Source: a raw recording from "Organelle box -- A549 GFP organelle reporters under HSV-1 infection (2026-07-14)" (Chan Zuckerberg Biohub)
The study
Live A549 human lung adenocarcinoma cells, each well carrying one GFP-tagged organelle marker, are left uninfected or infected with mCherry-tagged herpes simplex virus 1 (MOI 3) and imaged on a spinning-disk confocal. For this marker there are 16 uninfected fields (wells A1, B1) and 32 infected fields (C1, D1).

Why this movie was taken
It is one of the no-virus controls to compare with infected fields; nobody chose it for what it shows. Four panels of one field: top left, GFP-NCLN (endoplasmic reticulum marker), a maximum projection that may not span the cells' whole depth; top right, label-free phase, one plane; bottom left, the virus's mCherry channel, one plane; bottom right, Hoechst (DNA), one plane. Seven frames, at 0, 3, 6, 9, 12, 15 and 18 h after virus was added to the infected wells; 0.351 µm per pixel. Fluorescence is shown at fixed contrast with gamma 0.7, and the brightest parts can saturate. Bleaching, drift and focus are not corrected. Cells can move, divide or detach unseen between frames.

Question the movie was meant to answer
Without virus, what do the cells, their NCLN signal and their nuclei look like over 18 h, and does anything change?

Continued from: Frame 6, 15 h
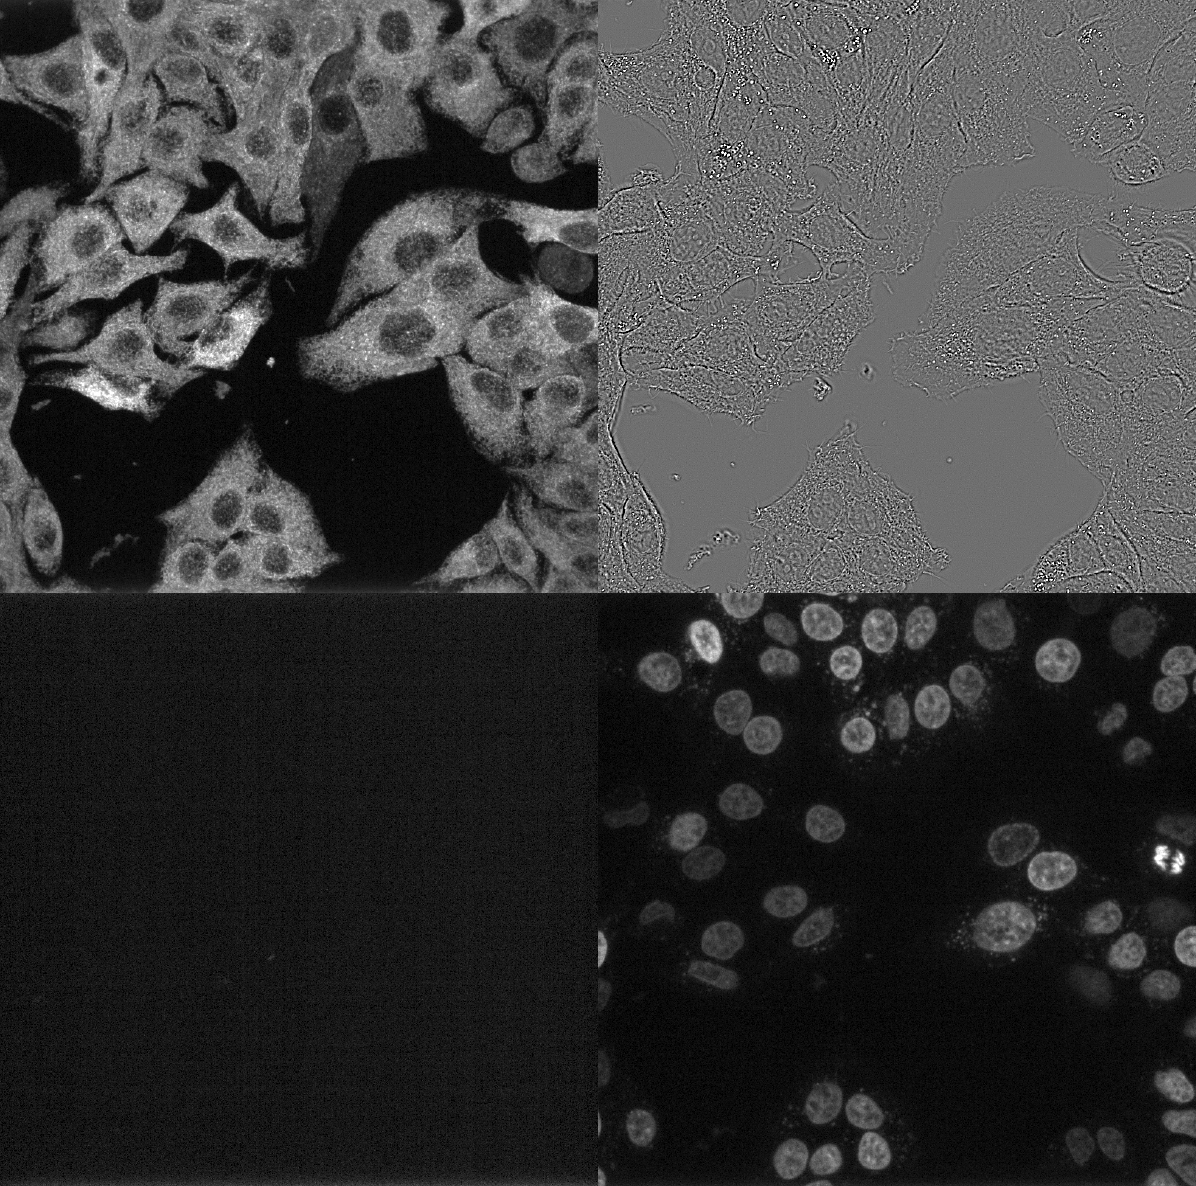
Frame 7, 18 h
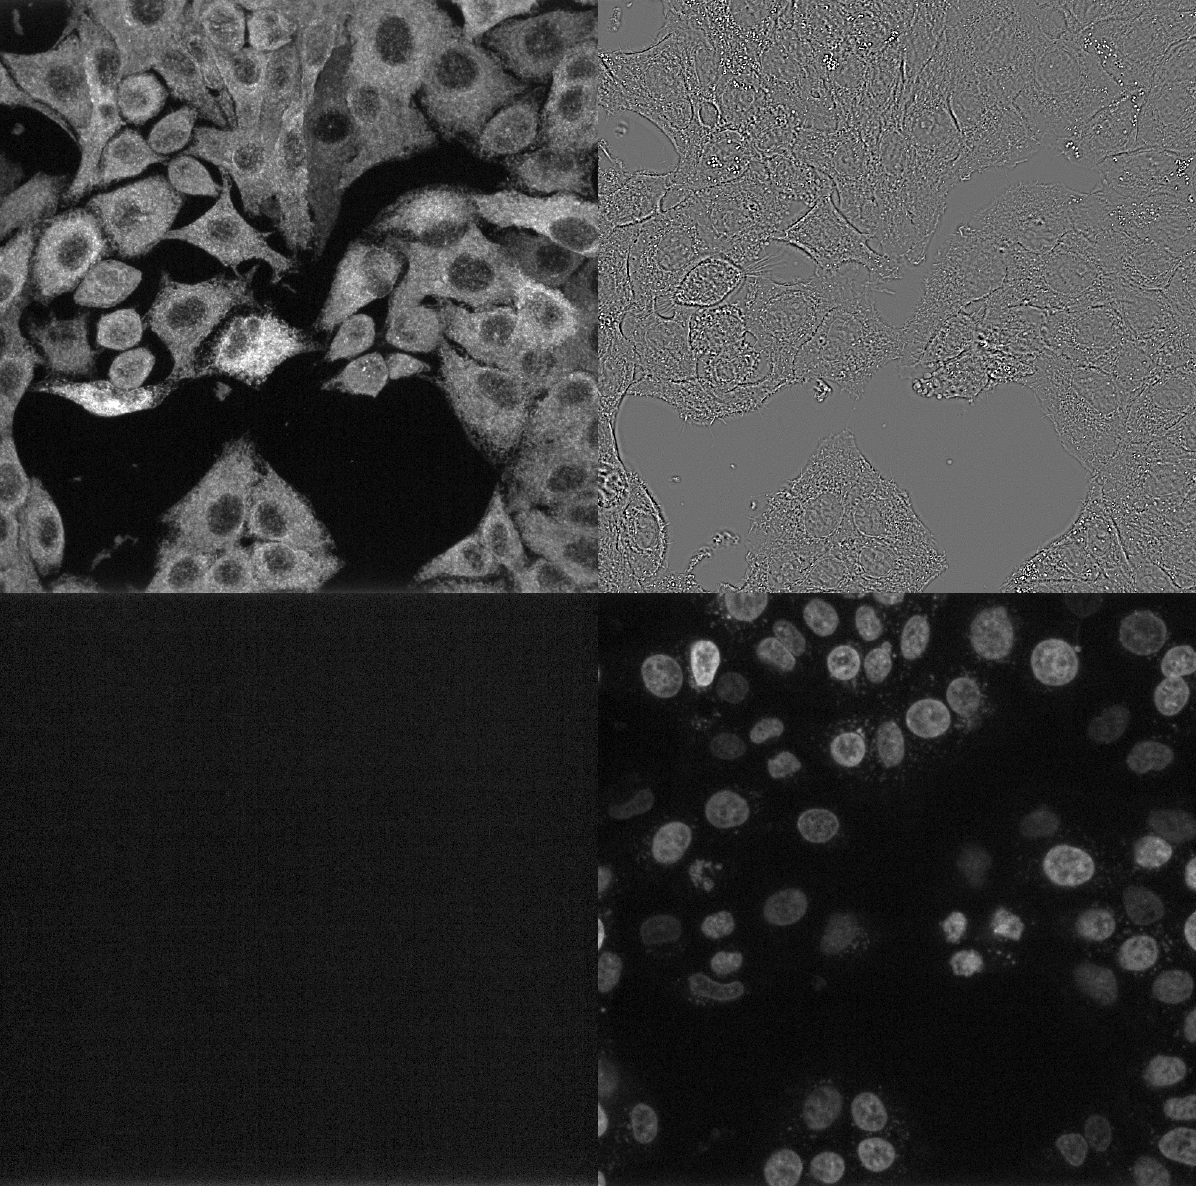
The uninfected cells end the movie with divisions in several islands. In the right island, the large cell with one very large nucleus (about 275 µm² at 15 h) is replaced by compact cells holding three small, bright nuclei (roughly 70 to 100 µm² each). This suggests a three-way division of a polyploid cell, as multipolar spindles can produce in cancer lines [PMC2289843], though two unseen divisions or arrivals remain possible. A fourth NCLN piece has no clear nucleus; a nucleus-free, granule-rich lobe lay at this margin earlier, so the piece may be its remnant. Just above, two nuclei replace one in the neighbouring cell, probably another division.

Two neighbours in the upper island have probably become four cells, and a compact pair nearby may be fresh daughters too. In the left-central island, one cell has become two compact daughters, and another has rounded around clumped chromatin, probably in early mitosis. The upper-right daughters have spread. The dim-NCLN mitotic cell has probably divided: a dim, spread cell with a smooth nucleus fills its gap, and a second dim one touches the field edge.

The brightest left-central cell stays bright around an indented, out-of-focus nucleus, suggesting thickness. Elsewhere NCLN stays granular and cytoplasmic. mCherry remains absent.

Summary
Uninfected A549 cells grow as flat islands, rounding up to divide and spreading again afterwards, while their ER (GFP-NCLN) fills the cytoplasm and passes to the daughters. At 0 h the islands are separated by wide gaps, and a metaphase cell in the lower cluster becomes two interphase daughters by 3 h. NCLN and Hoechst dim together at 3 h and recover by 6 h; another field of this well dims too, but one from well A1 does not, so focus or tilt is likelier than ER loss. At 6 h an upper-island cell is in metaphase; by 9 h two extra interphase nuclei lie nearby. More divisions probably finish unseen by 12 h. At 15 h a dim-NCLN cell at the right island's edge is probably in anaphase, and by 18 h several fresh daughters appear in three islands. One left-central daughter, born by 6 h, stays rounded until after 12 h. Nuclei in view rise from roughly 44 to 70, through division and probably some immigration. Cell cover rises from about 51 to 76% of the field, and no death is established.

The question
Without virus, the cells stay attached, migrate and keep dividing for 18 h. NCLN remains granular and cytoplasmic, weaker over nuclei. Most nuclei are smooth ovals, interrupted by mitosis (0, 6, 15 h, and probably 18 h). No cellular mCherry signal appears; the 15 h speck coincides with debris. What changes is cell number, crowding and shape. NCLN per cell area falls by about 23% from 0 to 18 h, and by a similar amount in two other control fields (wells A1 and B1), so a modest decline is normal here. Cell cover rises by about half over the same time, so thinning by spreading could contribute; bleaching and real loss cannot be separated from it. The movie answers clearly for appearance, but only partly for NCLN amount. Sixteen control fields exist, and fields of one well are not independent.

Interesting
1. The right island's coarse-chromatin nucleus, among the largest at 0 h (about 190 µm²) and the largest single one by 15 h (about 275 µm²), stays undivided through 15 h; by 18 h three small nuclei replace it. This could be multipolar division of a polyploid cell (moderately confident). A nucleus-free NCLN piece beside them may be the remnant of a lobe already at that margin from 0 to 12 h, not a product of the division. Imaging every 5 min with labelled tubulin and histone, and measuring DNA content, would test it.

2. Two touching nuclei at the upper island's lower left stay paired from 0 to 15 h, then are replaced by four between 15 and 18 h. They may be sisters with matched cycles; near-simultaneous division is fairly likely, sisterhood is a guess. Lineage tracking against unrelated neighbours would test it.

3. NCLN level differs persistently: one upper-island cell stays dim for 18 h, and a few left-central cells stay a little over twice as bright as the typical cell throughout. The dim right-island cell that divided after 15 h probably left two dim daughters. This could reflect stable, perhaps heritable, tag expression (moderately confident for the dim cells); thickness may explain the bright ones. Three-dimensional imaging with a second ER marker, plus sorting dim and bright cells and regrowing them, would separate these.

